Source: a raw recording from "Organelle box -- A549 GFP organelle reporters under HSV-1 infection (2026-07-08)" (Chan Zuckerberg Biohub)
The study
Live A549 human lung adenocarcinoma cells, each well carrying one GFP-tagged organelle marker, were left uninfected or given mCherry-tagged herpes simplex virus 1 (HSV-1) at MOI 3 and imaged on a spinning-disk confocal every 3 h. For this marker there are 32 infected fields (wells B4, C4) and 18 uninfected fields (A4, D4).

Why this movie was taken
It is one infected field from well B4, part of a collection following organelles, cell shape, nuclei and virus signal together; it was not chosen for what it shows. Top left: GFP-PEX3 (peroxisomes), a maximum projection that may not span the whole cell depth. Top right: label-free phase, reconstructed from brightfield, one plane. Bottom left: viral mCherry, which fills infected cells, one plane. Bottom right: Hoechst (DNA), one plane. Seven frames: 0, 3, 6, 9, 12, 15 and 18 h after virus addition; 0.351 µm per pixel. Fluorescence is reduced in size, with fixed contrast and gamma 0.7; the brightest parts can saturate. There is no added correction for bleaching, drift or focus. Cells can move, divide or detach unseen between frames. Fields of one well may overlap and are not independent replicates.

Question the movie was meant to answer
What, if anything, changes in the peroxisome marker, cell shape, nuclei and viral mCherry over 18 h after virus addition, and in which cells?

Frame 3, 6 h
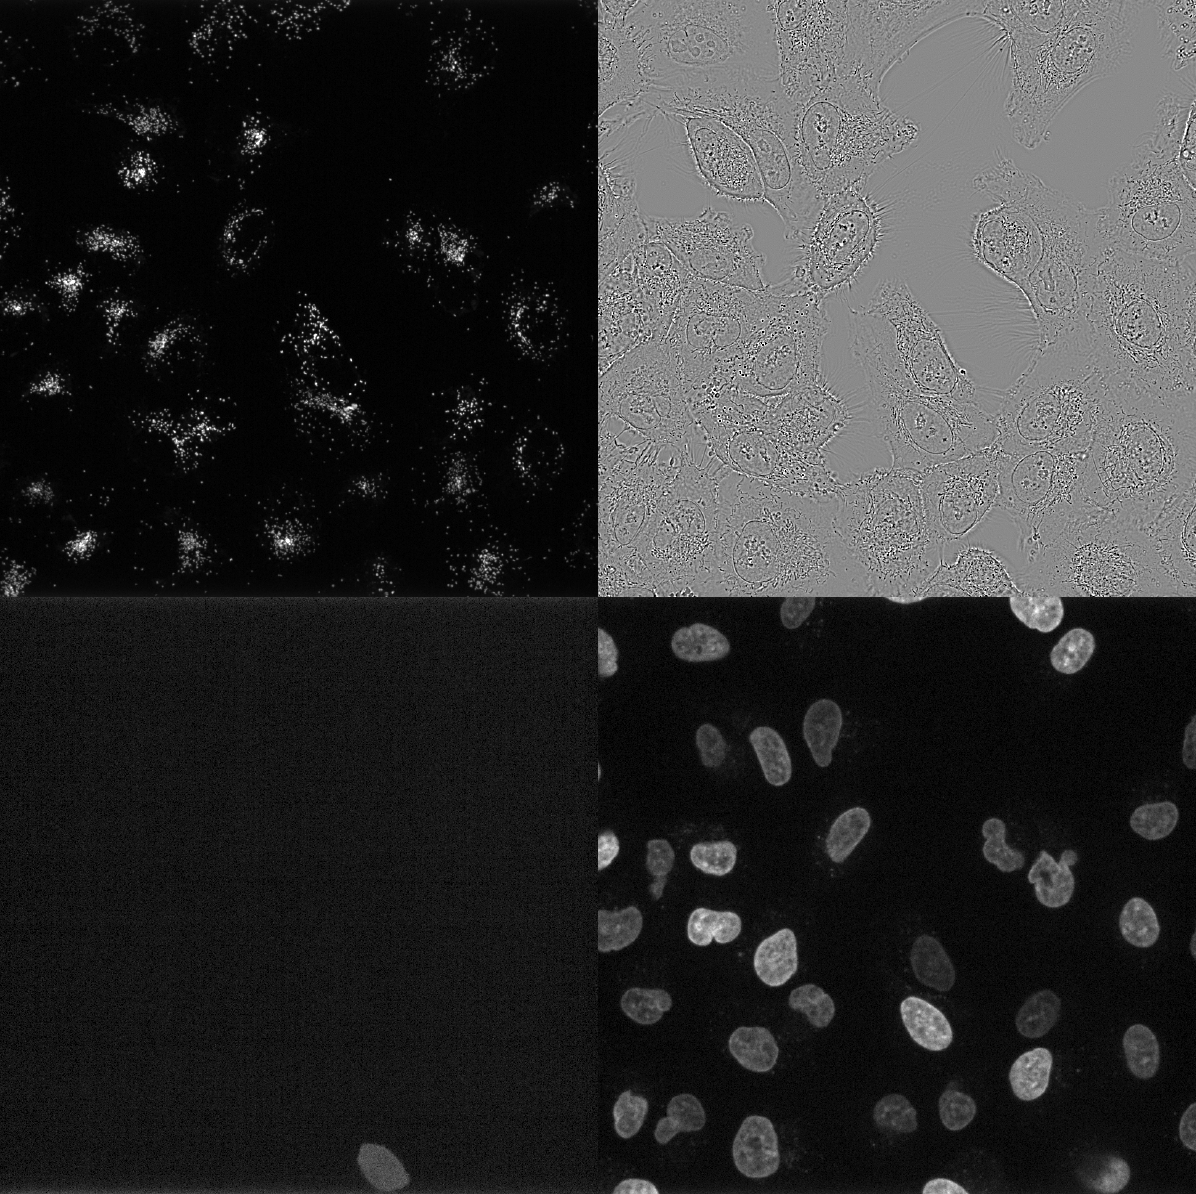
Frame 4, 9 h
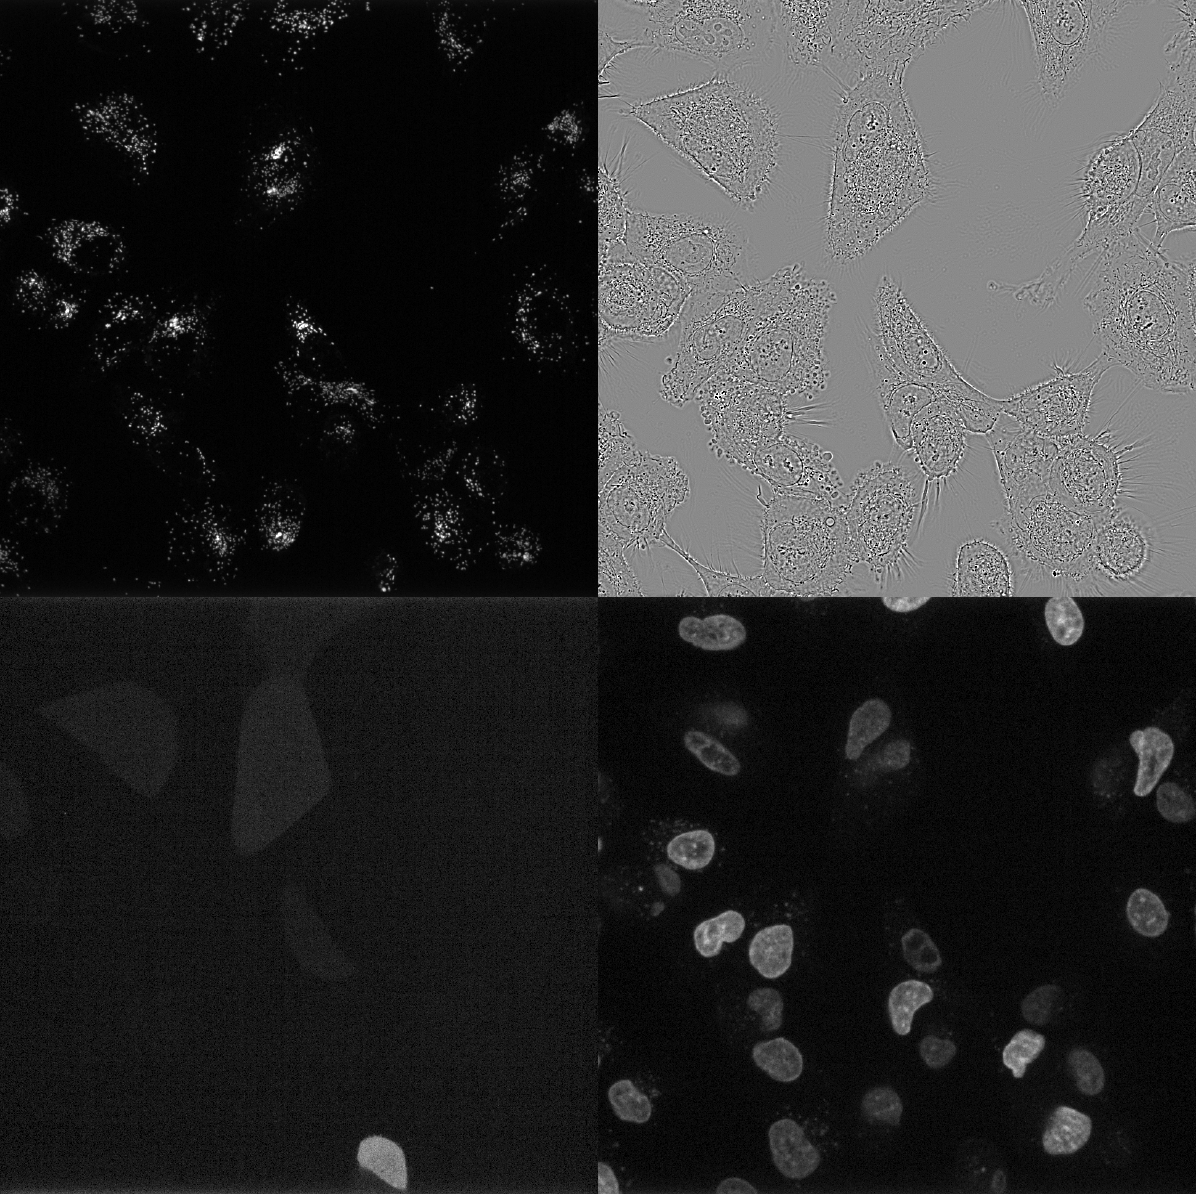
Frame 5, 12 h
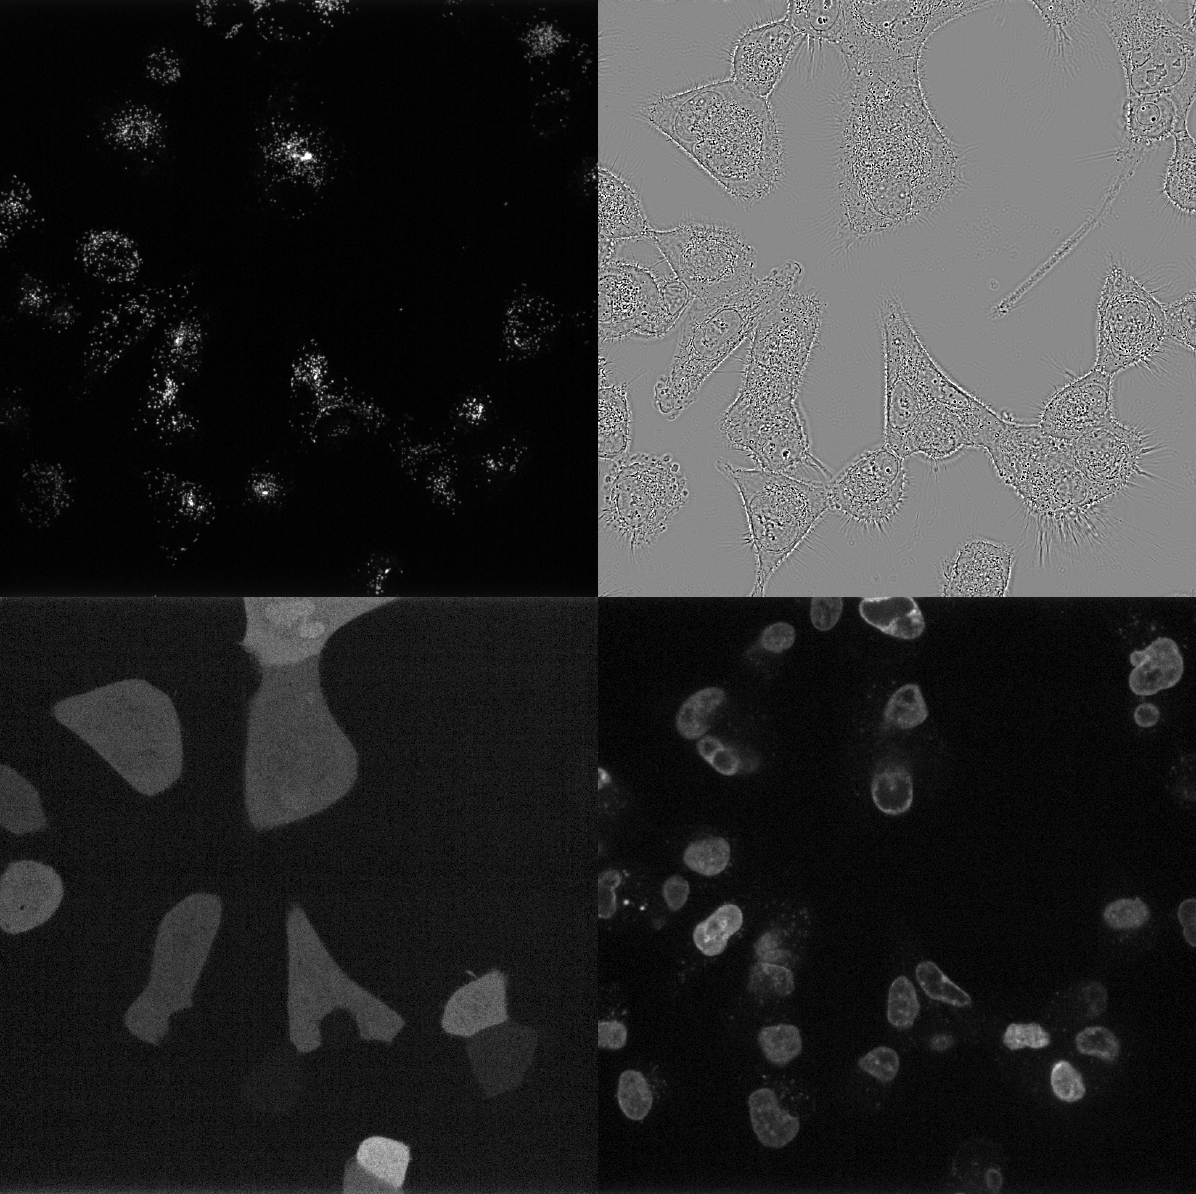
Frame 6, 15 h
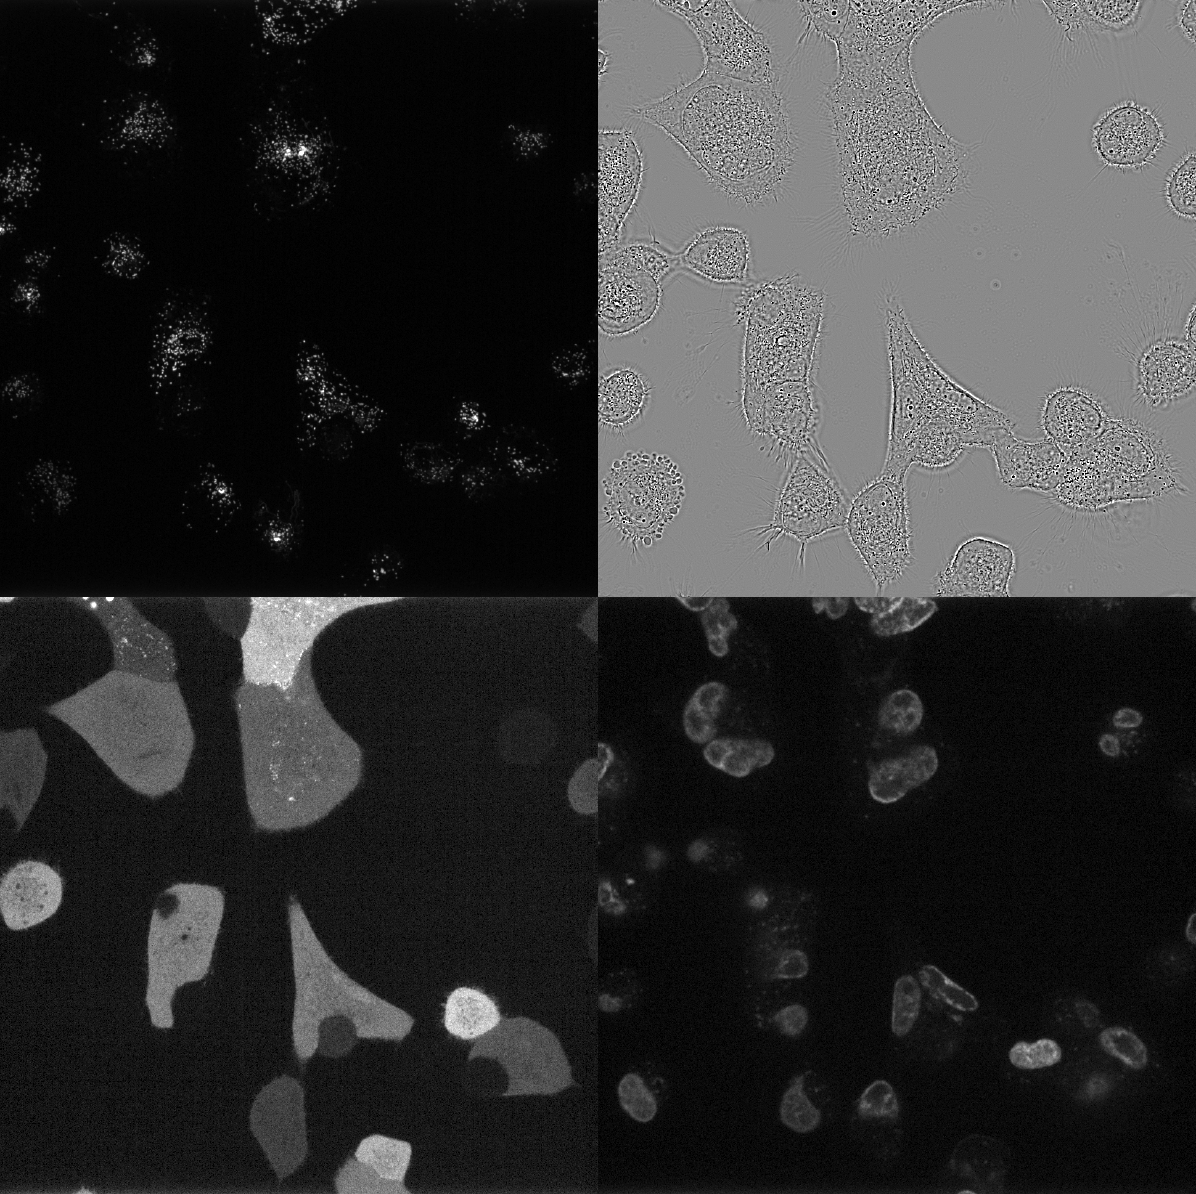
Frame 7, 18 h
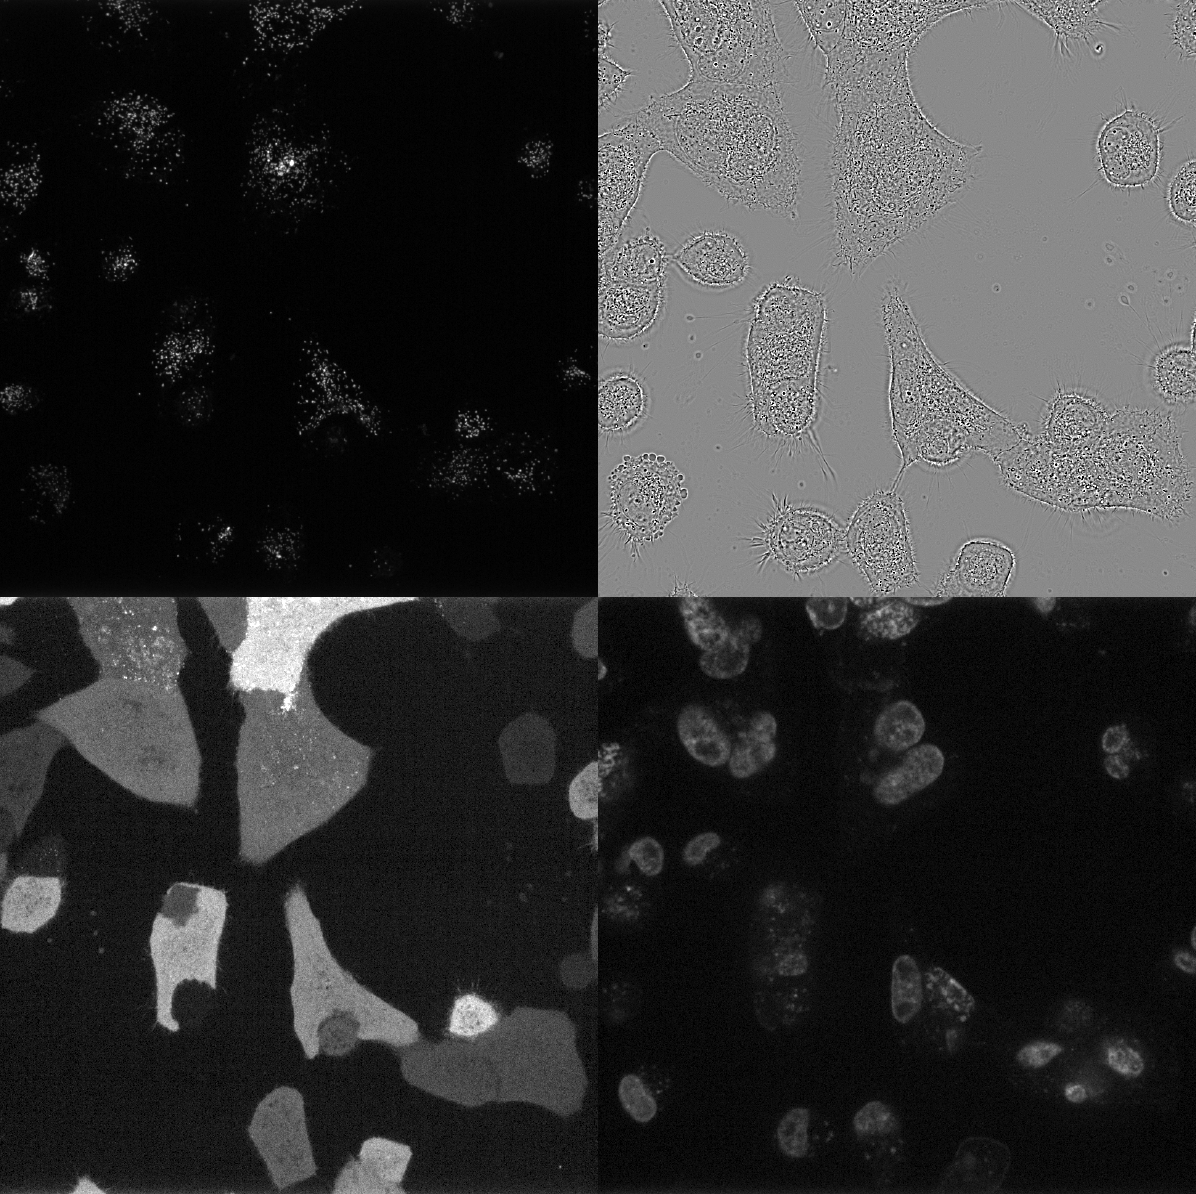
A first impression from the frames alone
Retraction and GFP-PEX3 loss run ahead of, and apart from, detectable viral reporter. Seen: the sheet retracts from 6 h, when only one lower-edge cell has mCherry. The earlier measurements put the steepest PEX3 loss over mCherry-dark areas, while large positive cells keep more. Uninfected fields stay covered and keep at least 85% of their signal. Known: incoming vhs and immediate-early proteins can act before late genes. Inference: dark cells may be infected but stalled or delayed, with host shutoff and weakened adhesion, or may be responding to infected neighbours. If so, reporter-negative does not mean unaffected, and positive cells may be those that tolerate infection best. Detachment, rounding and limited projection depth could contribute.

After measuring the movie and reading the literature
Many infected cells shrink before the virus marker shows
In herpes-infected lung cell cultures, many cells pull in, and probably dim in a peroxisome marker, about one frame (3 h) before the virus's red marker is detected in them; 23 of the 27 dark cells that could be followed to the end turned red, so most look like cells at an earlier stage of infection, although 17 others were lost from tracking with their fate unknown.

HSV-1 makes epithelial cells contract, detach and stop making host protein. The first reader saw the sheet open and GFP-PEX3 dim while most cells lacked viral mCherry, and proposed that dark cells are affected separately from positive ones.

What cannot be tested comes first: there is no immediate-early stain, inactivated virus, vhs mutant or endogenous peroxisome marker, so whether dark cells are infected, and why they change, is inference.

At field level the observation holds. Covered area in the main field falls from 0.78 at 3 h to 0.71 and 0.58 at 6 and 9 h, when mCherry covers 0.5% and 10%. All four infected fields opened retract by 9 h; both uninfected fields do not.

Per cell the lead is real as a group shift but short. In 42 tracked cells aligned to their own mCherry onset, territory one frame earlier was 0.83 against 1.04 in time-matched uninfected cells, lower than their median in 36 of 42. Counting only the 28 cells truly dark at that frame, it was 0.88, with 22 of 28 lower. Six hours before onset there was no retraction. A sustained territory fall preceded onset in 20 of 42 cells, against 8 of 40 uninfected cells crossing that line by 9 h. The main field alone contributes six aligned cells and a weak lead (0.95).

GFP-PEX3 also dims early, but less securely. Three hours before onset it reads 0.63, 0.71 or 0.81 by territory, small disc and wide disc, and the last does not differ clearly from uninfected. Maximum projection of contracting cells could produce part of this; 13 strictly dark, still-spread cells were nonetheless dimmer by all three measures.

'Apart from the reporter' is not supported. Of 47 cells dark at 9 h, 27 could be followed to 18 h and 23 turned positive; 3 of the 20 lost had also turned, and 17 are unknown. Dark covered area shrinks to 3-8%. Selective loss of dying dark cells remains possible. Whether positive cells keep more marker depends on the measure, so 'tolerance' is unresolved. Much of the impression that loss sits in dark areas is vacated ground: 34-81% of GFP loss lies over pixels that end bare.

The nearest paper shows vhs-dependent shutoff in cells with undetectable or very low viral antigen. What is left as new is only the timing of retraction and GFP-PEX3 dimming against this reporter. A published statement that HSV-1 increases peroxisome biogenesis warns against reading tag loss as peroxisome loss. The practical lesson: mCherry-dark cells at 6-12 h in these wells are not a safe uninfected control.

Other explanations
1. Projection or geometry contributes to GFP dimming (about 60%); sole cause (about 20%).
For: wide disc weakens the effect.
Against: 13 strictly dark, still-spread cells are dimmer by all three measures.

2. Vacated ground makes loss look concentrated in dark areas (shown as an accounting fact: 34-81% of loss). It does not explain decline in tracked surviving cells.

3. Uninfected bystanders responding to neighbours (about 10%).
For: neighbour effects published in HeLa; 17 lost cells unresolved.
Against: 23/27 convert. Secondary infection is not excluded.

4. Stalled or abortive infection as the main state of dark cells (about 7%).
For: 4/27 followed cells never exceed 3, 2 of them never exceed 1 after 9 h; main track 15 ends dark with GFP 0.33.
Against: few. Selective loss of dying dark cells could hide more.

5. Bleaching, drift or focus (below 5% as main cause): uninfected GFP sums stay 0.86-1.14.

6. Tracking or territory error: uninfected false crossings are 20-25% by 9 h, so single-cell calls are unreliable and only group shifts are used.

7. Incoming-particle or inoculum toxicity: not testable, no UV-inactivated control.

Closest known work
Nearest: PMC6070287 (opened at passages). At HSV plaque edges, cells with undetectable or very low ICP4/VP5 show profound vhs-dependent translation shutoff, and antigen-positive cells behind have recovered. Same: a host effect precedes detectable viral marker. Differs: measures new protein synthesis; shutoff cells look morphologically normal; no peroxisomes, no tracking. Left as new: only the timing of retraction and GFP-PEX3 dimming against this reporter in A549.

PMC6249643 (opened at passages): HSV-1-GFP HeLa, MOI 10, CPE from 8-10 h. Same live-cell CPE timing; no per-cell ordering against the reporter in passages read.

PMC6570482 (opened at passages): ICP4-YFP in fibroblasts; 45% ICP4-negative at 5 h, interpreted as abortive with low viral transcripts. Same: negative is not unexposed. Differs: here most followed dark cells convert.

PMC10374626 (opened at passages): fixed HeLa/A549 multiplexing; HeLa neighbours altered at 9-12 h.

PMC10317221 (opened at passages): suggests CPE follows high late-protein production; our reporter class is unknown, so no conflict can be claimed.

PMC9366835 (opened at passages): states HSV-1 increases peroxisome biogenesis, opposite in direction to GFP-PEX3 dimming.

PMC7539533 (opened at passages): HSV-1 proteome; no PEX3 in passages found, tables not read.

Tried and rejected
- A 6 h lead: rejected for retraction (1.02 vs 1.04), measure-dependent for GFP.
- GFP ratio at 6 or 9 h predicting onset time: rho -0.02 and 0.19, not significant.
- 'Positive cells tolerate best': measures disagree in sign.
- GFP per nucleus at 6 h: infected 0.82-0.93 vs uninfected 0.82-0.98, no difference.
- Lost dark cells: at 9 h those never seen positive had GFP 0.67 and territory 1.0, vs 0.68 and 0.82 in converters, so they dim similarly but had not retracted.
- Tracks break often (33 full interior infected tracks); late nuclear counts are unreliable. A gallery of 12 tracks looked consistent at small size, not an exhaustive check.

